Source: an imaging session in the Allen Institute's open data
# Visual cortex after the picture goes away: pauses, rebounds and eye movements in a mouse that sprinted and rested

When this mouse ran, a flashed grating excited layer 2/3 of its primary visual cortex. When it rested, the same grating quietened that layer, and the neurons became active in the grey gap between flashes instead. Their burst rose just before the next flash was due, so the resting cortex seemed to be predicting the stimulus. It was more probably rebounding from the previous one.

Much of what is distinctive in this session happens in those gaps. The end of a grating can set off a brief pause across the network, which depends on the animal's state and, unexpectedly, on the grating's orientation. Suppressed neurons climb for as long as an omitted grating leaves the screen blank. Deeper down, many neurons report which way the eye is jumping, and a weaker signal appears before it moves.

## The circuit and the experiment

Primary visual cortex (V1) receives the retinal image through the thalamus and passes it to higher areas, including its lateral neighbour, LM. Both areas also receive signals about arousal and movement. Here they were imaged together for 73 minutes, about 11 times a second, in a 102-day-old male mouse. The calcium indicator, jGCaMP8s, was concentrated in cell bodies and expressed without regard to neuron type, so excitatory and inhibitory cells are mixed.

The sample holds 1,711 neurons, 834 in V1 and 877 in LM, at roughly 60, 200, 300 and 400 µm below the surface. These depths probably correspond to the border of layers 1 and 2, layer 2/3, the border of layers 3 and 4, and layer 4 or upper layer 5. Activity is given as percentage change in fluorescence (ΔF/F).

The mouse watched passively. Large drifting gratings appeared for 0.37 s, separated by 0.33 s of grey. In the main block one grating, the standard, appeared 2,134 times. It was occasionally replaced by a deviant: a grating rotated by 45° or 90°, a frozen grating, or nothing, 35 times each. Mixed blocks before and after showed 14 directions, frozen gratings and blanks in random order, so that each was rare but none broke a pattern. The second ran into a faster version without gaps. A later irregular block showed the standard at unpredictable intervals, and other moving stimuli filled the last 22 minutes. Stimulus-specific activity reached half its peak 0.10–0.12 s after onset, both early and late in the session.

The mouse was an exceptional runner. By the wheel's reading, it ran for 68% of the session at a median 60 cm/s, covering about 1.7 km. It also had spells of rest, meaning a still wheel and a pupil narrower than about three quarters of its running width.

## Rest reverses the response of upper V1

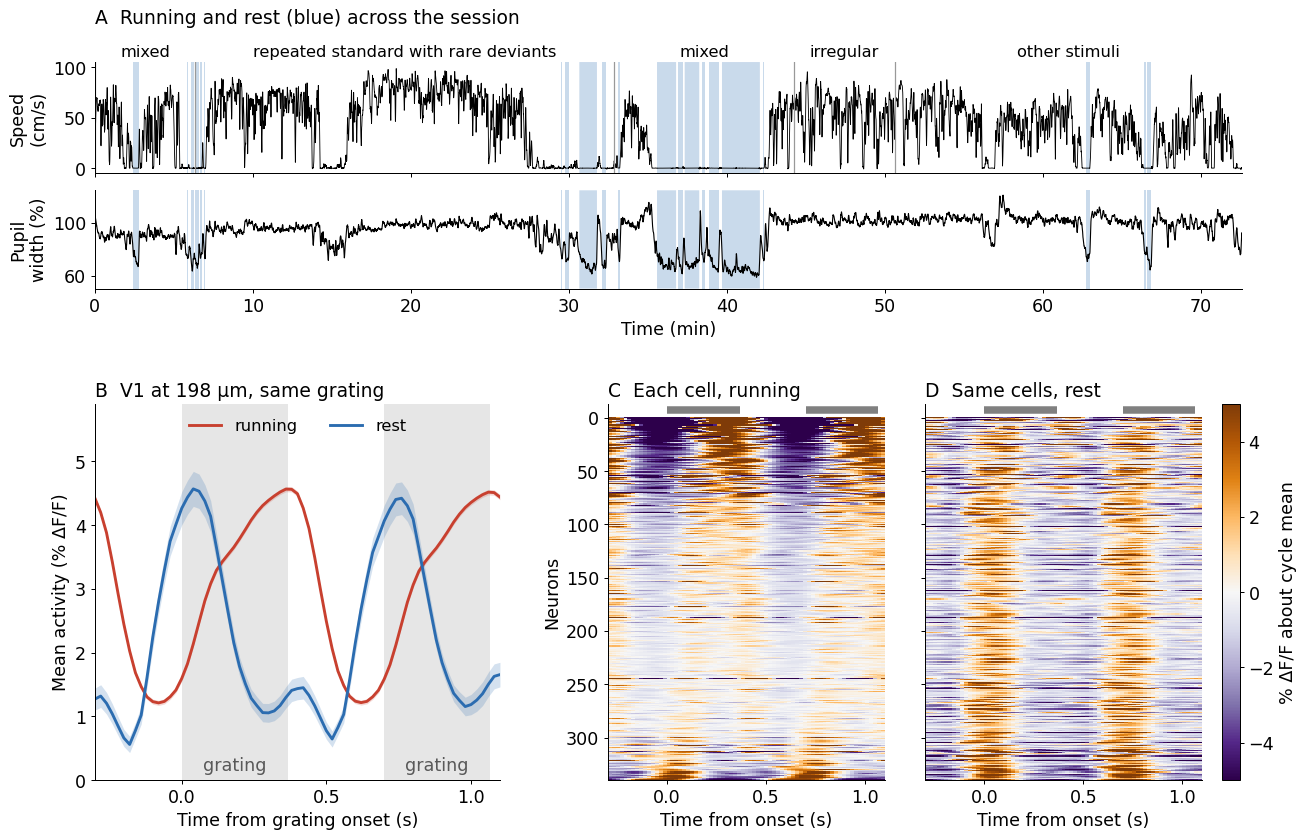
During running, V1 neurons at 198 µm gained on average 2.7% ΔF/F between the end of the gap and the late part of the standard grating. At rest they lost 2.2% (panel B). Given equal numbers of trials, 48% of these 340 cells rose and 6% fell during running, whereas 4% rose and 59% fell at rest. Nearly a quarter switched from a significant rise to a significant fall, and almost none switched the other way (panels C and D).

The resting fall starts from the top of a burst, and is only 0.4% if measured from the average of the whole gap. But gratings also had opposite effects when compared with a blank screen. Across the main and mixed blocks, these cells averaged 4.2% during a grating and 2.8% when it was omitted in the running mouse. In the resting mouse the figures were 1.9% and 4.0%. Yet their average over a whole cycle of the standard changed little, at 2.8% running and 2.3% resting. State mainly changed when the cells were active.

The change was graded. The response was near zero when the mouse stood still with a wide pupil, 1.4% at a slow run and 3.2% above 85 cm/s. The reversal recurred across separate spells of rest, held at different gaze positions, and was present before any correction for glow from surrounding tissue. LM at the same depth lost its net response at rest (from +1.9% to −0.1%) without clearly reversing.

The resting cortex still saw the gratings. Which of the 14 directions had been shown could be read from V1 on 96% of held-out running trials and 84% of resting trials. LM barely suffered, at 98% and 96%.

Running is known to raise visual responses, partly by relieving inhibition. A plausible account of the reversal is that a large grating recruits both excitation and broad inhibition in layer 2/3, and state decides which wins. Inhibition was not measured here, and the smaller resting pupil also admits less light.

## At rest, gratings end in a pause and a burst

In the resting mouse, activity dropped at every depth of both areas after a grating vanished. In the mixed blocks it reached a trough 0.18–0.24 s later, then shot up to a peak at 0.29–0.36 s. The swing was largest near 300 µm, about 6% ΔF/F in V1 and 5% in LM, and was 2–3% at the shallowest and deepest levels. After the repeated standard the peak came slightly later, and the swing near 300 µm was 4% and 3%. Half of all neurons took part in the rebound, including two thirds of those in V1 at 198 µm. At the two middle depths, activity rose over this interval on 89% of resting trials and only 23% of running trials.

The next grating was due 0.33 s after the last one ended, so the burst was well under way before it arrived. In V1 at 198 µm the burst occurred at full size when the coming grating was omitted. When the preceding grating had been omitted, the rise at the middle depths shrank from 1.9% to 0.5% (27 trials). The burst therefore depends mainly on a grating having just ended. In V1 at 317 µm a grating's onset set off a similar dip and recovery. The resemblance to anticipation probably comes from a close match between the circuit's rebound time and the gap the experimenters chose, although the mouse never rested in the irregular block, which would have tested this.

Other work has described a 3–5 Hz rhythm in mouse V1 that visual stimuli can trigger, that reduces responsiveness (Einstein and colleagues, 2017), and that involves the loop between thalamus and cortex (Nestvogel and McCormick, 2022). The pause and burst have about the timing of one such cycle. A shared thalamic source would explain why V1 and LM recovered within a few hundredths of a second of each other, but that is an inference.

## During running, the pause depends on orientation and context

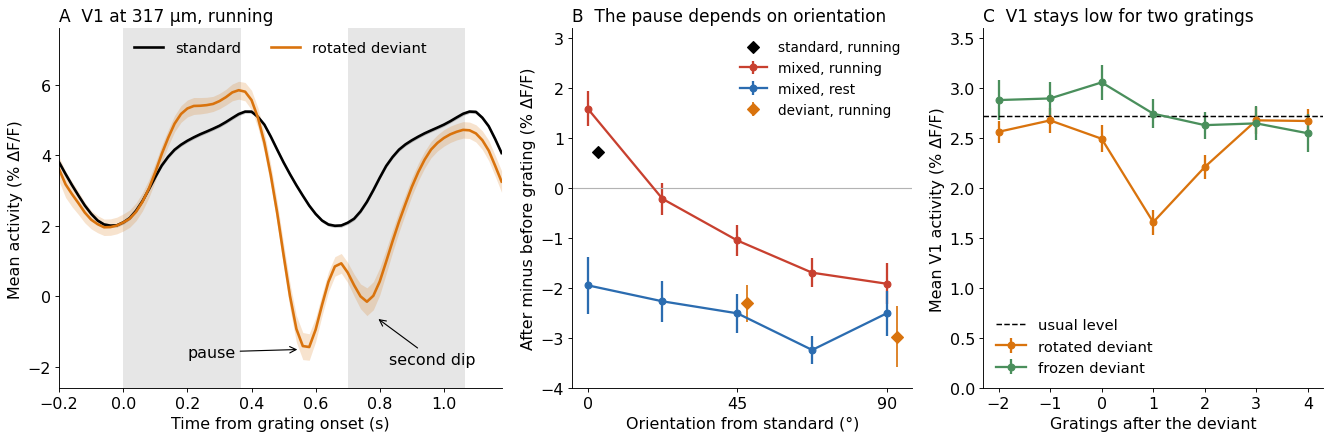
Running did not abolish the pause, which was now clearest in V1 at 317 µm. After a standard, these cells relaxed smoothly. After a rotated deviant they plunged, averaging 2.6% below their pre-stimulus level around a trough 0.19 s after the grating ended (49 trials, panel A). They recovered partly and dipped again 0.2 s later, just as the next grating came on. The pause appeared in uncorrected fluorescence, in the surrounding mesh of axons and dendrites, and on trials without an eye movement. Speed changed by only about 3 cm/s and pupil width by less than 1%.

This looks like a reaction to surprise, but the mixed blocks show that no surprise is needed (panel B). There, with every direction equally rare, activity at the same moment was 1.6% above its starting level for gratings of the standard's orientation. On average it fell with rotation, to 1.9% below for the perpendicular orientation. The gradient was already present in the first six minutes, before the standard had been repeated that day. Orientation was not everything: a grating tilted by 22.5° gave −1.6% drifting one way and +1.4% drifting the other. At rest, every orientation produced a pause.

Context deepened the pause. Deviants took activity 2.6% below its starting level, against 1.6% for the same gratings in mixed blocks, a borderline difference. The fall from the grating response itself differed clearly, at 6.3% against 3.8%, and still did at matched running speeds. By that measure orientation explains about half of the difference between deviant and standard.

The aftermath also depended on context. The second dip was absent in the mixed blocks. After a rotated deviant, mean V1 activity fell from its usual 2.7% to 1.7% during the next standard, was 2.2% during the second, and recovered by the third (panel C). The same gratings in mixed blocks were followed by a drop about a third as large, although the stimuli that came next also differed. Frozen deviants left no such trace. LM was spared at 197 µm but dipped at greater depths.

Why one orientation should escape the pause is unknown. Familiarity from an earlier day is possible, but published work finds that familiar gratings evoke more 5 Hz ringing (Journal of Neuroscience, 2021; PMC8018737), the opposite of this pattern. My guess is that an inhibitory circuit with its own orientation bias produces the pause. The final position of the stripes, which was fixed for each direction, could matter instead.

## Repetition and rarity change responses modestly

The usual effects of this kind of experiment were present during running. Neurons that preferred the standard, identified in a separate block, reached 65% of the activity that the same grating produced in mixed blocks, with no dependable difference between V1 and LM. Neurons preferring the 90° deviant were 28% more active than when that grating appeared in a mixed block (95% interval 19–37%), or 60% if each response is measured from the level just before it. The gain in activity was an uncertain 14% for the 45° deviant and absent for the frozen grating. The deviants least like the standard gained most, which is what orientation-specific adaptation would produce, since mixed blocks tire every orientation a little. A separate error signal is possible but not required.

The largest average deviant response came from LM at 293 µm: 6.8% to the 90° grating against 0.6% to the standard. A few cells dominated that average. Thirteen of the 202 neurons there favoured near-perpendicular gratings by more than 20% ΔF/F, compared with about 5 of 334 just above them. The strongest reached about 200%. They responded vigorously in mixed blocks too, so their apparent enthusiasm for the deviant was mostly ordinary tuning.

## Suppressed neurons fill the gap when a grating is omitted

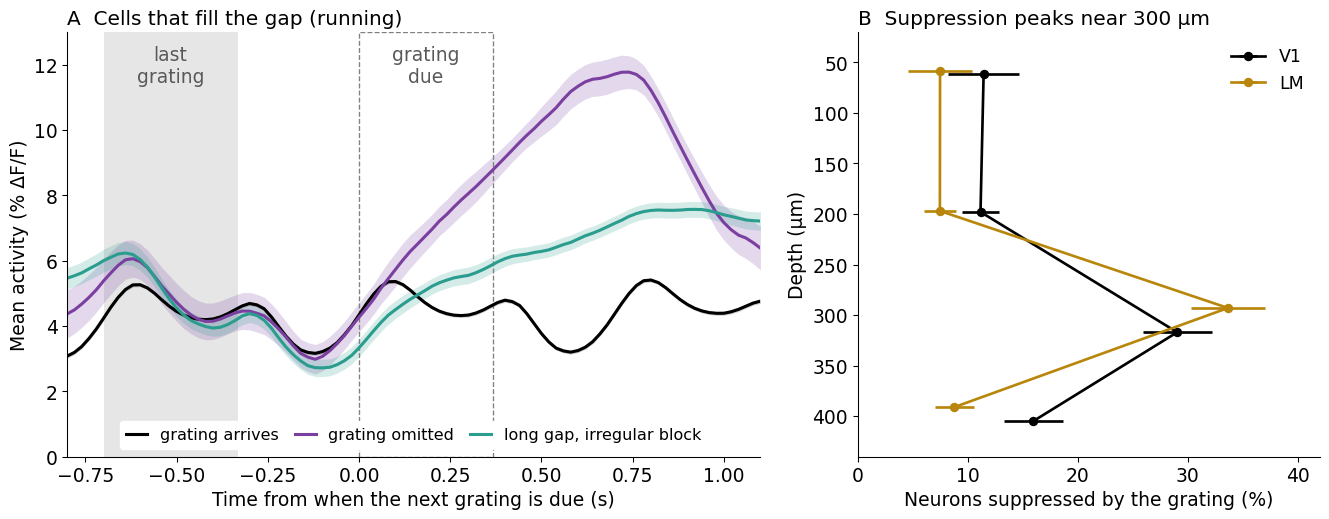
In the running mouse, a grating that followed a long gap suppressed 15% of all neurons and excited 37%. Suppressed cells were concentrated near 300 µm in both areas, making up 29% of V1 and 34% of LM there, against 7–16% at other depths (panel B). Nearly all of them also dimmed in uncorrected fluorescence. Ongoing activity was highest near 300 µm, which may make suppression easier to see at that depth.

Suppressed cells supplied most of the response to omission. When a standard failed to appear, 167 neurons increased their activity, 13% of V1 and 6% of LM, where chance would give about four cells. Of these, 60% were suppressed by gratings, compared with 10% of other neurons.

Panel A follows 226 such gap cells, identified independently in the mixed blocks. They began to climb about 0.1 s before the next grating was due. If it arrived, it cut the climb short. If it did not, they kept climbing, with no distinct jump at the missed moment, until the following grating stopped them 0.7 s later. Much the same cells climbed during long gaps in the irregular block, where no particular moment could be expected (correlation across all neurons 0.72).

The likely mechanism is release from the inhibition that each grating imposes. This agrees with reports that visual cortex ramps straight through omissions (Science Advances, 2025; PMC12094227) and that such ramps reflect relaxation from the last stimulus (Science Advances, 2026; PMC13496207).

One result resists the simplest version of that account. At equal times after the same grating, and with the mouse running in both cases, these cells climbed 6.6% in the regular block against 3.4% in the irregular one. They were picked under regular timing, which favours that outcome, but even cells picked in the irregular block climbed about 30% more in the regular one. Expectation might add to the climb. So might a rebound that builds over many closely spaced gratings, although the length of the preceding interval had no clear effect. The irregular block also came later, so this session cannot decide.

## Deep neurons signal eye movements, starting before the eye moves

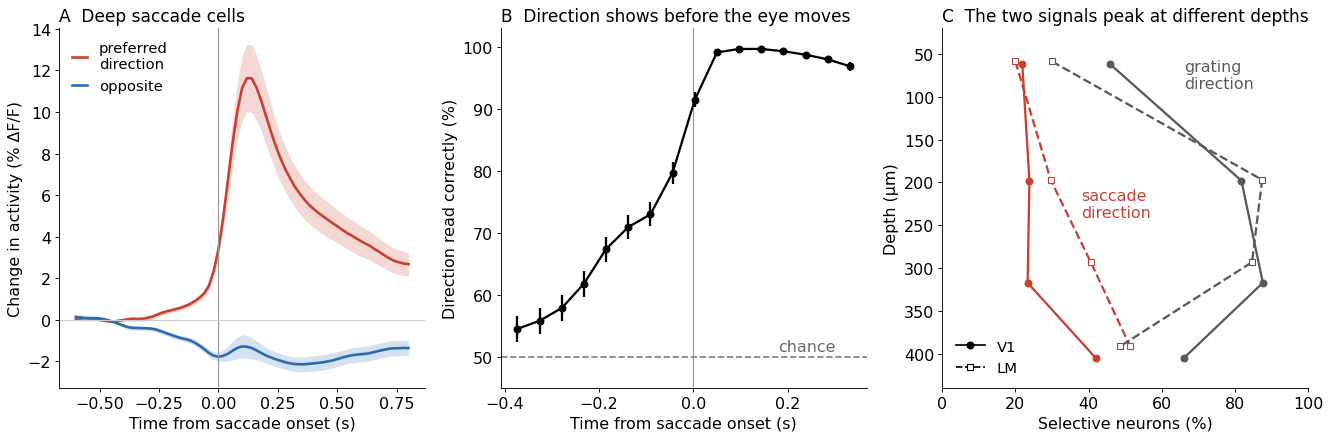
The whole recording contained 537 well-separated horizontal saccades, the quick jumps of the eye. A third of all neurons distinguished the two directions, after allowing for running speed, pupil size and starting eye position. With directions shuffled, essentially none did. The strongest deep cells rose by about 12% ΔF/F for their preferred direction, peaking 0.12 s after the eye began to move, and were suppressed by about 2% for the opposite direction (panel A).

This signal had a different depth profile from visual tuning (panel C). At the middle depths, 82–88% of neurons distinguished grating directions, falling to 66% in deepest V1 and 49% in deepest LM. Saccade selectivity rose with depth, from 24% near 200 µm to 42% near 400 µm in V1, and from 30% to 51% in LM, helped by deep cells being otherwise less variable. Eighty deep neurons were enough to identify the direction of 93–96% of saccades, against 74–86% for eighty at the middle depths.

Image motion is unlikely to be the whole cause. The population identified the direction of all 91 saccades made during grey gaps, although the screen's edges stayed visible. It also predicted direction with 73% accuracy from activity 45–140 ms before the eye moved (panel B). Starting eye position alone did as well, at 77%, and running speed gave 61%. But among saccades matched so that these clues were useless, the neurons still reached 71%. This early signal was spread thinly, with only a few dozen neurons showing it reliably on their own. Movement of the brain cannot be excluded entirely, but cells with opposite preferences lay intermingled, and their preferences only weakly resembled those of the surrounding tissue.

Miura and Scanziani (Nature, 2022) showed that V1 receives a non-visual, direction-specific saccade signal from the pulvinar, a higher thalamic nucleus, that it precedes the movement, and that its influence grows with depth. The same pathway probably operates here, and this session shows an equally strong or stronger signal in LM. It could help both areas tell the eye's movement from the world's.

## Similarity extends little beyond touching neighbours

Tuned neurons within 20 µm of each other had slightly similar direction tuning, with correlations of 0.09 in V1 and 0.11 in LM. At 20–40 µm these fell to 0.03 and zero. V1 kept that faint similarity, about twice the level of random pairs, out to 80 µm. Cells stacked above one another at different depths were also barely alike, at 0.04 in V1 and about zero in LM. Shared trial-to-trial fluctuations during running fell from about 0.08 between touching cells to 0.03 at 20–40 µm and 0.02 across the field. Between V1 and LM they were still 0.014.

Weak local clustering of tuning has been reported in mouse V1 (Nature Communications, 2016; PMC4974656). Here it is strongest within about one cell body, where light leaking between neighbours could explain it. The circuit looks like a fine mixture of preferences that share a weak, widespread input.

## What this session can and cannot show

These are observations from one mouse on one day, with one field of view at each depth. Most rest fell in the middle of the session, and the focal plane drifted by 7–11 µm, which weakens comparisons between distant blocks. Calcium imaging at this rate can show a pause and a rebound but cannot characterise a 5 Hz rhythm well. The thalamic and inhibitory mechanisms are borrowed from other work or guessed.

Within those limits, three signals that resemble prediction or surprise had simpler sources, at least in part. The burst before a grating followed from the previous grating. The pause after a deviant needed only the right grating, though context deepened it. The omission response came mostly from cells released from suppression. The clearest advance information in this cortex concerned the mouse's own next eye movement.

